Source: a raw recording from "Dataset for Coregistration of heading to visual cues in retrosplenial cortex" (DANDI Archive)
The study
The authors image calcium activity in mouse retrosplenial cortex, in local neurons or in axons arriving from other areas, while a motorised chamber turns around the head-fixed animal. They ask how this region aligns the sense of heading with visual landmarks.

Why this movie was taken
It is one of many recordings, made to collect axon activity across headings; this excerpt was not chosen for what it shows. Awake female mouse SKKS093 walks with the floor of an air-floated chamber with identical cues on opposite walls; lighting is not recorded. Axons and boutons from the anterodorsal thalamic nucleus carry virally delivered GCaMP (6s in the file, 7b in the paper), brighter when an axon is active. One two-photon fluorescence panel, 1.09 µm per pixel, about 414 µm wide. 180 frames, 0 to 53.7 s, 0.3 s apart; each averages 3 raw frames, with 2x2 binning and light smoothing. Timing assumes 10 raw frames/s; another file field says about 20. Contrast is fixed; motion and bleaching are uncorrected. Chamber still 0 to 3.8 s (heading about 128°), then turning at about 19°/s; back at the starting heading at 22.6 and 41.2 s.

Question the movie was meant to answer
Does activity in these axons vary with chamber movement or the mouse's heading relative to the cues, and if so, where and when?

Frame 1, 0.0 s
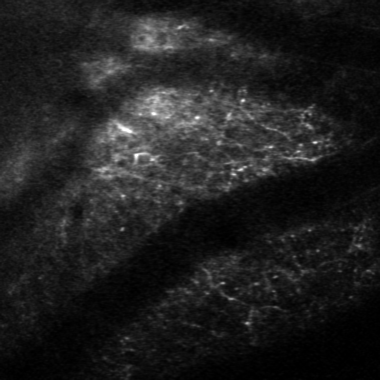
The anterodorsal thalamic nucleus is a relay of the head-direction circuit: in other work, many of its neurons fire when the animal faces one preferred direction, and their axons carry that signal to retrosplenial cortex, densely to the superficial layers. Here those axons form a mesh of thin branches studded with bright points, probably boutons, where calcium entering with each spike would drive transmitter release. Broad dark bands split the arbor and are most likely blood vessels at the brain surface blocking light, so missing signal there does not mean missing axons.

Because the head is fixed, the turning chamber provides visual cues and walking-related signals without the matching vestibular rotation. Axons tuned to heading should brighten once per turn, about every 19 s; those following the cues alone could do so twice, since opposite walls look the same. GCaMP's slow decay will smear each response over tens of degrees.

For now the chamber is still at about 128°. A few segments stand out, including a short thick stretch, a hooked branch and clustered boutons near the vessel edge, above a diffuse haze that probably mixes out-of-focus axons. They may be active at this heading, or simply hold more indicator or lie better in focus; one frame cannot separate these.

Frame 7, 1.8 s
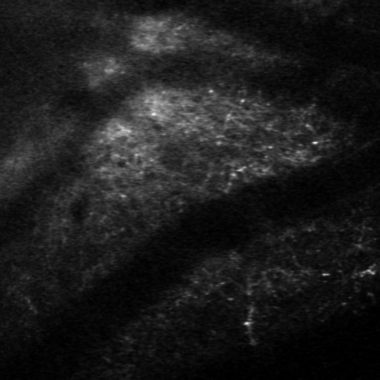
Different thalamic axons are trading activity while the chamber is still. The short thick stretch and the hooked branch fade steadily, as does a long slanting branch across the large vessel from them, which is nearly gone by 1.8 s. From about 1.2 s, a neighbouring upright branch lights along its length, brightest at one probable bouton, and a cluster farther along that side of the vessel follows. The fading fits calcium clearing and slow GCaMP decay after firing drops, and the faster rise fits new spikes invading whole branches.

Many boutons, including those at the vessel edge, stay in place and similarly bright, so a focus shift alone is an unlikely explanation, though a small one could contribute. The thick stretch and hook therefore probably stood out at first because they were active, not just well filled.

A fixed heading should hold a tuned population steady, so the internal heading estimate may be drifting, or walking or arousal may be involved. Chamber rotation during this interval cannot be the cause. What the chamber did before the clip is not recorded, however, and the whole mesh also loses about an eighth of its brightness, so part of the fading could be the tail of earlier firing.

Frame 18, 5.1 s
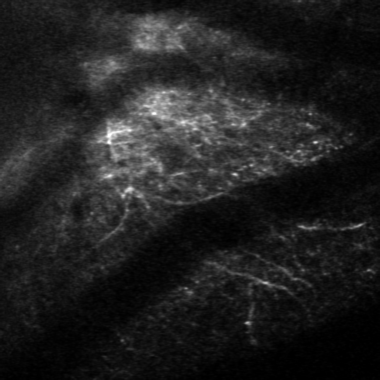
A new set of thalamic axons becomes active soon after the chamber starts to turn, and the mesh as a whole brightens with them. Through the rest of the still period the earlier activity mostly subsides: the cluster along the vessel fades and the mesh loses about another tenth of its brightness, while the upright branch persists. Little changes in the first 0.7 s of turning. Then, between 4.5 and 5.1 s, the whole mesh gains about a quarter, and long continuous branches light up on both sides of the large vessel, including a forked arbor, a fibre following the vessel edge and a crossing of bright branches in the mesh. Spikes invading whole axons would explain such fast brightening along their length.

By now the chamber has turned about 25°, so the bright axons may share a preferred heading, and some may be branches of one cell. The broad rise suggests that turning, walking or arousal also recruits many axons at once; only later turns can separate these. The upright branch, though dimmer, and the vessel-edge boutons stay in place while the tissue shifts by only about 1 µm in the plane, arguing against a large focus shift, but a small one could still contribute.

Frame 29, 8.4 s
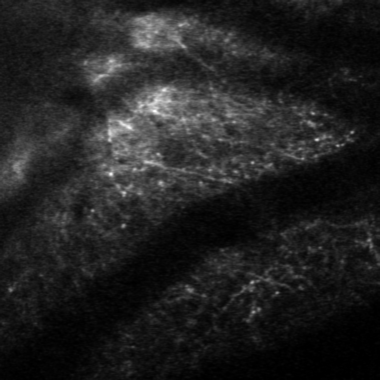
The thalamic axons now take turns, with one active set giving way to another while the chamber keeps turning. The forked arbor and the paired long branches across the large vessel are brightest around 5.7 to 6.3 s, 35 to 50° into the turn, then fade. The arbor is nearly gone by 7.8 s, and so is the vessel-edge fibre. A fine beaded fibre crossing the upper dark band lights by 5.7 s and weakens only by 8.4 s. A long branch through the lower mesh appears at about 7.8 s, followed by a curved branch and bouton cluster across the vessel at 8.4 s, near 87°.

Staggered recruitment fits cells with different preferred headings, each firing briefly and leaving a slow GCaMP tail. A single arousal or movement-onset signal explains this less well, though the first set could still be an onset response. The vessel-edge boutons largely persist, but some focus change remains possible. If heading-tuned, the arbor should return near 24.5 s; a purely cue-driven response could also appear near 15 s.

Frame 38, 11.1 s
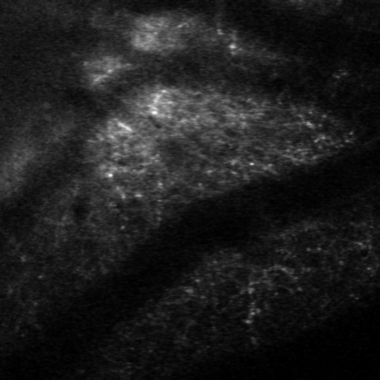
The turning chamber continues to draw on successive sets of thalamic axons. The long lower-mesh branch drops sharply by 9.0 s, and the beaded fibre over the upper dark band and the curved branch across the vessel soon follow. Between 9.0 and 9.6 s, about 100 to 110° into the turn, the short thick stretch brightens, as do a second short segment in the upper mesh and, from 9.3 s, a forked twig. The twig and second segment then fade, while a bouton pair above the upper band strengthens from about 10.2 s. An upright beaded row across the vessel is clear by 10.8 s; it lies along the upright branch that was active before the turn.

This order still fits differently tuned cells, with GCaMP outlasting their spikes. The thick stretch and the upright branch, however, were also bright at the initial heading, which is neither this heading nor its opposite, so simple tuning to heading or to the repeated cues explains them poorly.

Some vessel-edge boutons now dim, so they are less reliable focus markers, although other bright boutons in the mesh persist.

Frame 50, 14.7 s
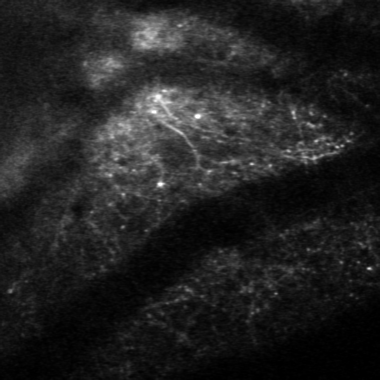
The turning chamber still moves activity from one group of thalamic axons to another, now past half a turn. By 12.3 s, about 160° into the turn, several branches in the upper mesh light along their lengths, including a long diagonal fibre, then weaken as calcium clears. The short thick stretch and the bouton pair above the upper band fade after 12.3 s, and the upright beaded row after 12.9 s.

Boutons at the vessel edge strengthen again from about 13.5 s. Between 14.1 and 14.7 s, near 207°, a curved branch and separate bright boutons on both sides of the vessel light abruptly. The branch follows the diagonal fibre at first but bends toward the vessel, so it may be a neighbouring axon.

The headings opposite the first set's have begun, and the forked arbor has not clearly returned, weakening a purely cue-driven account for it, though its opposite peak is due around 15 to 16 s. The vessel-edge revival could be a half-turn repeat, but a different axon or a small focus shift could look similar.

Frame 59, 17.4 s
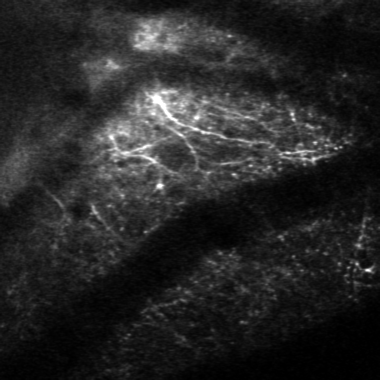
Thalamic axons fire in two bursts here, and much of the population rises, dips and rises together. By 15.6 s, about 225° into the turn, a long diagonal axon lights from its thick upper end to the vessel edge as the curved branch peaks. Both fade through 16.8 s, as GCaMP would after firing drops. A bead cluster across the vessel brightens with them and dips sharply at 16.8 s.

Between 16.8 and 17.4 s, near 260°, the diagonal axon brightens abruptly again and a branching arbor beside it lights, along with fibres at the vessel edge and in the lower mesh. The bead cluster recovers fully, and the curved branch stops fading and begins to rise. The tissue shifts by about 2 µm and back around 16.8 s, so a brief focus change may deepen the shared dip. The arbor is much brighter than in the first burst, however, so new spiking is also likely, perhaps with a shared drive such as arousal or walking.

The diagonal axon takes a different path from the branch that lit near 160°, which ran closer to the curved branch. Its two bursts, about 35° apart, could be one broad tuned response briefly interrupted. No clear return of the first forked arbor is seen at 15 to 16 s, further weakening a purely cue-driven account for it.

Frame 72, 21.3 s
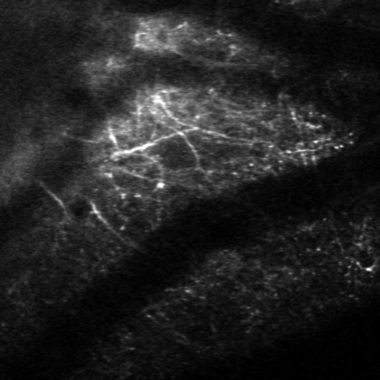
A large group of thalamic axons peaks together between 18.0 and 18.6 s, about 270 to 280° into the turn, then hands over to fewer branches. The diagonal axon, the arbor beside it, a second diagonal fibre in the upper mesh and a branch bending toward the vessel are all bright. The second fibre is mostly gone by 20.1 s, and the arbor's curved arm weakens after 19.2 s, although its end bouton stays bright. The diagonal axon dims gradually, as clearing calcium and slow GCaMP would produce.

Meanwhile, a straight branch strengthens from 19.2 s until it stands out at 21.3 s, near 333°. Because it rises as the curved arm falls, the "arbor" noted at 17.4 s probably includes at least two overlapping axons.

The handover fits neighbouring preferred headings and makes a shared arousal signal an incomplete explanation, though a small focus shift could contribute. If heading-tuned, the large group should return near 37 s.

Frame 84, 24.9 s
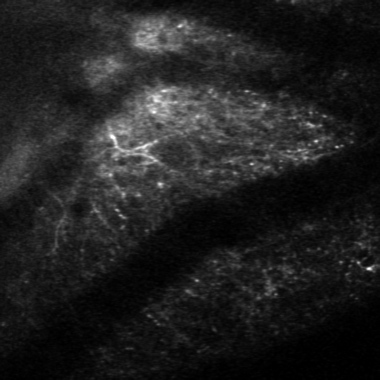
The thalamic population hands over again as the chamber passes its starting heading at 22.6 s, and an arbor from the first turn fires a second time. The straight branch loses about half its brightness between 21.6 and 22.5 s, while the long diagonal axon goes on fading gradually, as it has since about 20 s. Meanwhile the thick stem and two arms of the arbor that peaked at 18.0 to 18.6 s brighten again and are strongest around 22.8 to 23.4 s. From 23.1 s a fibre along the vessel edge and a branching fibre below the mesh also light; both fade by 24.9 s, while the stem stays bright.

The arbor's two bursts fall near 275° and near 10°, so one narrow preferred heading does not explain it. The crossing, vessel-edge fibre and forked arbor of the first turn lie in other parts of the field and stay dim at 24.5 s, when a heading-tuned return was due. That prediction therefore fails, unless the internal heading has drifted, firing varies between turns or those branches have left focus.

Tissue motion blurs 22.5 s, so a focus shift may contribute. The arbor's close match to its earlier shape and the persistent boutons make it an unlikely sole cause.

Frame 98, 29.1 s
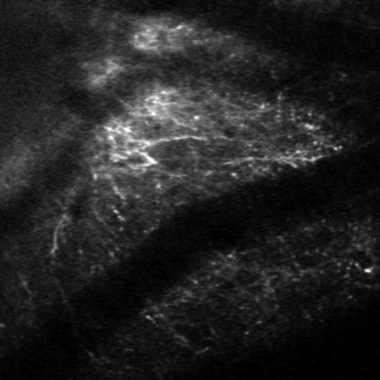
Thalamic axons keep handing over activity, and individual branches again prove to be several intertwined fibres. The thick-stemmed fork fires once more, peaking at about 25.5 s, 55° past the starting heading. A diagonal fibre in the upper mesh lights along its length by 27.0 to 27.6 s (84 to 95°) while the stem weakens; it follows the path of the first turn's diagonal axon, though more dimly. By 28.5 s the diagonal is fading and a long arched branch lights, seemingly continuing the fork's upper arm. Since this arm brightens as the stem dims, the fork probably contains at least two overlapping axons.

At 29.1 s, near 124°, a vessel-edge fibre and a descending branch have also brightened. Both were lit at about 23.7 s, some 100° earlier.

Staggered recruitment fits cells with different tuning, but these repeats do not come one turn apart. The diagonal axon returns roughly half a turn from its earlier headings, as a response to the matching opposite walls could, while the vessel-edge fibre and descending branch return much sooner. Internal heading drift or variable firing could also produce this. Opposite changes in neighbouring fibres argue against arousal or focus alone.

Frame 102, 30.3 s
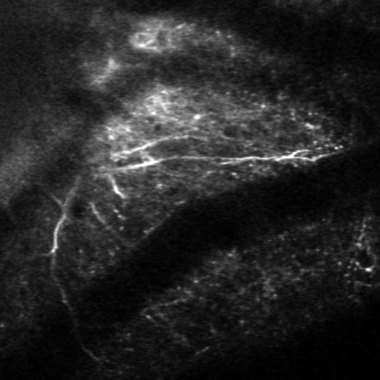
Spikes appear to be invading a widespread set of thalamic axon branches. Between 29.1 and 30.3 s, about 124 to 146° past the starting heading, the vessel-edge fibre strengthens and joins a long shaft crossing the lower mesh. The descending branch brightens with it to more than twice its 23.7 s level, shows fine side twigs and can be followed faintly across the large vessel. A short segment below the mesh lights as well. Their gradual, shared rise fits GCaMP integrating repeated spikes in one branching axon or in several similarly tuned ones.

The arched branch keeps a bright base but dims toward its far end. The shaft below it is joined to it by a short oblique link, so these fibres overlap or branch from one another.

Across the vessel, an upright bead row is clear by 30.0 s. It belongs to the bead cluster that has glowed since the first turn, not to the upright branch seen near 133° then. The long shaft was not noted at that heading either, so nothing here repeats at a matching heading. Fine mesh branches fade as smooth shafts emerge, so a small focus shift probably contributes.

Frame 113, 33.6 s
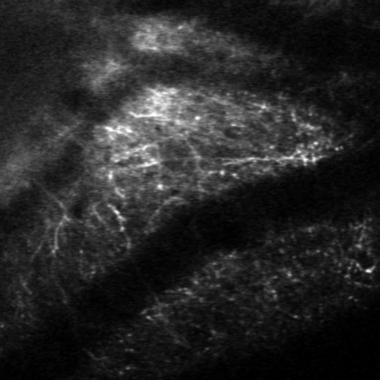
Thalamic axons again hand over activity near half a turn, but the fibres that light are not those seen at these headings in the first turn. By 30.9 s, about 160° past the start, diagonal fibres light in the upper mesh; they take a different course from the line that lit near 160° before. A beaded fibre descending to the vessel edge also brightens. By 31.5 s it seems to continue faintly across the vessel, suggesting that one axon could supply both sides.

An upright branch near the narrow end of the mesh peaks at 31.2 s, close to 165°. The same branch fired near 225° and 295° in the first turn, so its return comes at least 60° early. A bright bouton's branch toward the vessel strengthens through 31.5 s and fades by 33.0 s. A curved fibre then appears at the vessel edge near 201°, but it lies well away from the curved branch of the first turn's 207°.

So the sequence continues without repeating at matching headings, which weakens a fixed tuning to the chamber unless the internal heading drifts. The long shaft loses its middle stretch while both ends stay brighter, so it may contain overlapping axons. Its decline fits slow GCaMP decay, but a small focus shift probably adds to the changes.

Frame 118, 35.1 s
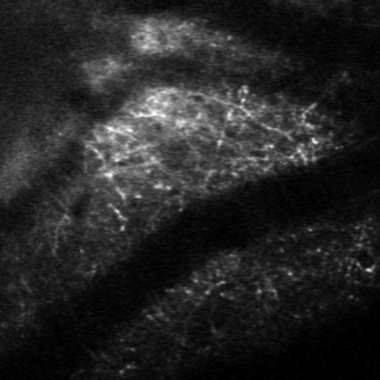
Thalamic axons hand over again as the chamber turns from about 211° to 240° past the start. A diagonal fibre in the upper mesh brightens by 33.9 s and is strong at 34.2 s. By 35.1 s a farther stretch toward the vessel edge stands out, while its upper part is weaker. Spikes cross such a distance in milliseconds, so this second-scale progression suggests overlapping axons or a shifting focal plane, not conduction. From 34.5 to 34.8 s, a looped bouton cluster and an upright beaded branch join nearby, while the vessel-edge fibre and the forked shafts below the mesh fade.

The long diagonal axon that lit near 225° in the first turn runs about 40 µm from this fibre and stays dim, and the present fibre was dark then, so this is not a return of that axon. Smooth shafts dim widely as fine beaded branches emerge, so focus probably contributes; the bright bouton across the vessel and several mesh segments persist. The large group expected near 37 s remains the better test.

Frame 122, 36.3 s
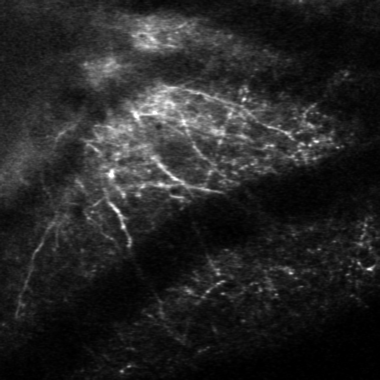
A widespread set of thalamic axon shafts lights about where the large group was predicted to return, but it is not that group. By 35.7 s, near 255° past the start, a thick curved shaft in the lower mesh, a vessel-edge fibre and the descending beaded fibre stand out. A fibre beside the dark oval in the mesh lights along its length by 36.0 s, and faint strands link shafts on both sides of the vessel.

The thick-stemmed arbor and the diagonal axon, the main members of the first turn's group, stay mostly dim. Instead, the descending beaded fibre, the bouton's branch along the vessel edge and a long branch outside the mesh fire for the second time within this turn: they last lit together at about 31.5 s, near 170°, only some 95° earlier. They are therefore broadly tuned, unreliable or following something other than chamber heading.

The tissue shifts by about 2 µm in the plane between 34.8 and 35.7 s, and the upright beaded row and much of the fine mesh fade as the smooth shafts appear, so a change in depth probably contributes. Persistent boutons limit its size.

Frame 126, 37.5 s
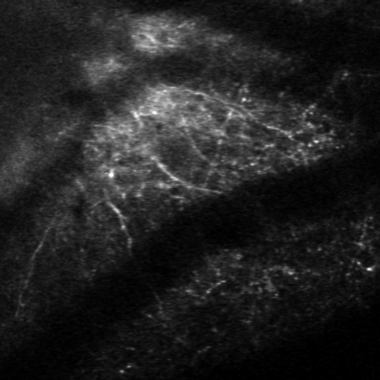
Activity in the thalamic axons recruited near 255° mostly subsides as the chamber turns from about 265° to 288°. The fibre beside the dark oval, the descending branch and the faint strands crossing the vessel all dim over about a second, and the strands are nearly gone by 37.5 s. Such a gradual fall fits calcium clearing and GCaMP decay after firing slows.

The thick curved shaft dims somewhat less, while the beaded fibre that meets it near the vessel edge breaks up into separate bright points. The two are therefore probably overlapping axons with different firing, although a small depth change could also favour one over the other. Bright boutons on both sides of the vessel persist.

In the first turn a large group peaked at 270 to 280°. At those headings now, the shafts on view follow other paths and are already fading, while the thick-stemmed arbor and diagonal axon of that group remain mostly dim. The predicted once-per-turn return therefore does not appear, whether because the internal heading has drifted, firing varies between turns or the earlier branches lie out of focus.

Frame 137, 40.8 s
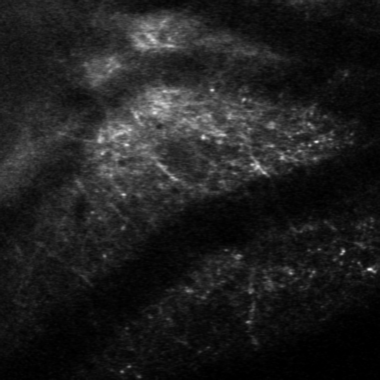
Thalamic axons pass activity to another set as the chamber turns from about 288° to 352°. The long fibre in the upper mesh, the descending branch and the long shaft below the mesh fade by 39.0 s. At that point, two short neighbouring branches at the mesh margin light and soon weaken, along with a diagonal strand above the dark oval. The thick curved shaft brightens again through 39.6 s, now following a steeper path to the vessel edge, supporting overlapping axons, then dims by 40.8 s as calcium clears.

Its two peaks are only about 60° apart, and it takes a different path from the straight branch that stood out near these headings in the first turn, so it is not a heading-tuned return. At 40.8 s, a beaded branch at the vessel edge and an upright beaded row across the vessel appear. The row lies on the upright branch active at the starting heading before the turn, which makes it a better candidate. Yet that branch was silent on the previous pass through this heading and also fired near 133° in the first turn.

Brief branches and points replacing smooth shafts suggest that focus still contributes, although clustered boutons near the vessel persist.

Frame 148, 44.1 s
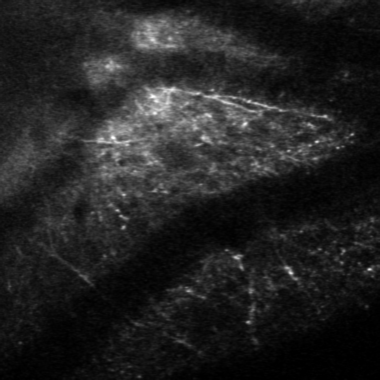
A branching thalamic axon, or several with shared tuning, fires strongly as the chamber passes its starting heading again. A long fork along the upper mesh margin is only a faint strand at 42.0 s, about 15° past the start. By 42.6 s (27°) its two arms and the zigzag near its base shine together, then dim gradually through 44.1 s (56°), as GCaMP would after a burst.

Forks also lit near these headings in the first two turns, but each lay in a different part of the mesh, so they are different branches and not returns. The lower arm does follow the path of the upper-mesh diagonal fibre that lit at 34.2 s, about 170° of turning earlier. That near half-turn repeat could be cue-driven, since opposite walls look the same, but one pair could also be chance.

The strand beside the dark oval and the beaded branch at the large vessel's edge fade by 42.6 s. Across that vessel, the upright beaded row weakens and recovers by 43.5 s, when a thin straight fibre also lights faintly on both sides of the vessel; a short neighbouring segment follows by 44.1 s. A small focus shift may contribute to these mixed changes, but the fork's brightness and slow fall make calcium activity its likelier main cause.

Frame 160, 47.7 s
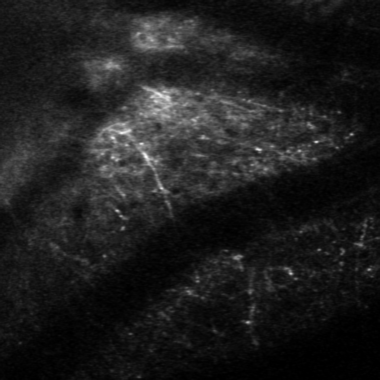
One branching thalamic axon, or several intertwined ones, fires a strong burst as the chamber turns from about 56° to 126° past the start. A thick diagonal shaft reaching the vessel edge, inconspicuous at 44.1 s, is lit along its length by 44.7 s and brightest around 45.3 to 45.9 s (79 to 91°). Its upper arm toward the zigzag and a fine side branch through the mesh brighten with it, as expected if spikes invade the whole tree. A faint strand carries on in line with the shaft across the large vessel and brightens at the same time, so this axon probably supplies both sides. All then dim over almost two seconds, fitting GCaMP decay.

The fork fades meanwhile, so the zigzag probably contains overlapping branches. The diagonal fibre that lit near 84 to 95° in the second turn ran through the upper mesh, well away from this shaft, so the two do not count as a return at a matching heading.

Across the vessel, a second upright bead row emerges from 45.9 s. The persistent first row makes focus alone an unlikely cause.

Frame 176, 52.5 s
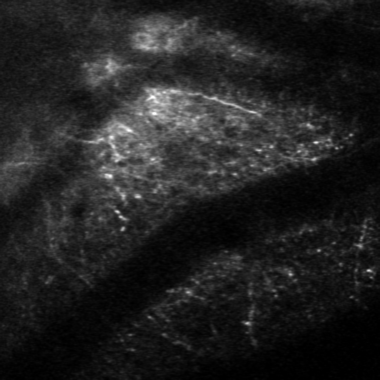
Thalamic axons hand over activity again as the chamber turns from about 126° to 219° past the start. The thick diagonal shaft keeps dimming and is nearly gone by 50.1 s, consistent with calcium clearing and GCaMP decay. At 50.4 to 50.7 s (near 180°) straight, aligned segments light together on both sides of the large vessel, then fade together by 52.5 s. At the peak a faint strand runs unbroken between them through the vessel's shadow, so one axon most likely passes the vessel and supplies both sides. It is the thin fibre that lit faintly near 50° in this turn.

The short thick stretch relights at about 50.7 s, and a short hooked branch at the mesh margin peaks near 51.6 s. By 52.5 s a long fibre along the upper margin lights abruptly. Its path is that of the fibre that lit at 34.2 s, one turn earlier at nearly the same heading, and of the fork's lower arm, which lit at about 30° in this turn. This is the clearest return at a matching heading so far, but its extra firing almost half a turn away fits a response to the repeated cues equally well.

Persistent upright bead rows argue against focus alone, though fine mesh changes may include some.

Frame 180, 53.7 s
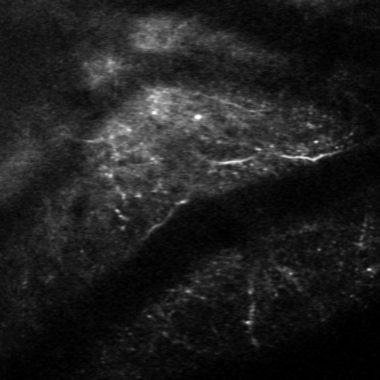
One thalamic axon, or several with shared timing, fires a sudden burst as the chamber turns from about 219° to 241° past the start. By 52.8 s a curved shaft in the lower mesh, a kinked fibre at the vessel edge, a thin branch farther along that edge and one intense probable bouton all light within a single 0.3 s step. They hold through 53.4 s and then ease slightly. The three segments lie roughly end to end, so they may be one axon weaving through the imaging plane. The upper-margin fibre meanwhile decays, as GCaMP would after a brief burst. Persistent upright beads and mesh boutons argue against focus alone.

The curved shaft and kinked fibre have fired together before, more weakly, at about 17.7 s (near 265°), 23.4 s (15°) and 30.6 s (155°), and the intense bouton was bright in the same periods. Such returns at scattered headings argue against one fixed preferred heading for this axon. Overall, staggered activity is what a heading-coding population could produce, but apart from the upper-margin fibre these branches have not come back at matching headings. Internal drift, unreliable firing, focus changes and fewer than three turns could all hide tuning, so it remains unproven.

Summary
Anterodorsal thalamic axons carry head-direction signals to retrosplenial cortex (PMC10932540). Spikes admit calcium, so GCaMP brightens along branches and then fades slowly. In this mouse the whole mesh dimmed by about a fifth while the chamber was still, and some branches traded activity: the short thick stretch and hooked branch of 0.0 s faded by 1.8 s. Turning began at 3.8 s; between 4.5 and 5.4 s the mesh brightened by about a third and new branches lit. Different sets followed, including a curved branch at 14.7 s, a large group at 17.7 to 19.5 s, long shafts at 30.3 s, a fork at 42.6 s, a thick shaft at 45 s and end-to-end segments at 52.8 s. Many axons fired more than once, usually a few seconds apart and rarely one turn apart: a thick-stemmed arbor at 18.3, 22.8 and 25.5 s, a beaded fibre at 31.5 and 36.3 s. Small tissue and focus shifts probably altered which branches were visible.

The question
Partly. Activity varied throughout turning, but this clip does not show it locked to heading. The forks near 25 to 55° on the three turns are different branches, the large group did not return near 37 s, and overall the pattern at one full turn was no more alike than at neighbouring offsets. The same comparison did find a one-turn return in another recording of this field from this mouse (rec_16005580). There the descending branch fired within about 10° of its main 30 s burst here, and the 45 s shaft within about 30°, so some axons may be tuned; other branches did not agree. The best return here is the upper-margin fibre at 34.2 and 52.5 s (about 220° past the start), which also fired at 42.9 s, nearly half a turn away. Opposite-heading repeats outnumbered same-heading ones (10 against 4 of 22 matched pairs), but these are few and not independent.

For movement, the mesh dimmed while still and brightened after turning began, here and in all four other thalamic-axon recordings checked, by roughly 10 to 40%. That supports a movement-related rise, but walking, arousal or tissue motion could cause it as well as rotation.

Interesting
1. Axons keep firing in sequence without returning at the same heading. In other work the thalamic heading signal drifts without visual cues (PMC10060160), and in disoriented rotating rats these cells fire without stable direction (PMC9770022). Drift is plausible here, since lighting is unknown and vestibular rotation is missing, but focus change could hide returns. Decoding many axons over many lit and dark turns, with depth tracking, would separate these.

2. The kinked vessel-edge fibre and mesh shaft fired together at 17.7, 23.4, 30.6 and 53.1 s, about 265°, 15°, 155° and 230° past the start. The locations match well, so a single fixed preferred heading fits poorly. Motion-corrected correlations and a depth stack would show whether this is one axon.

3. Single axons pass the large vessel and supply both sides. A faint strand joins the aligned segments at 50.7 s, and similar strands cross at 30.0, 31.5 and 45.9 s. I am fairly confident of this; one axon could thus give both territories the same signal. Sparse labelling with a structural marker would confirm it.

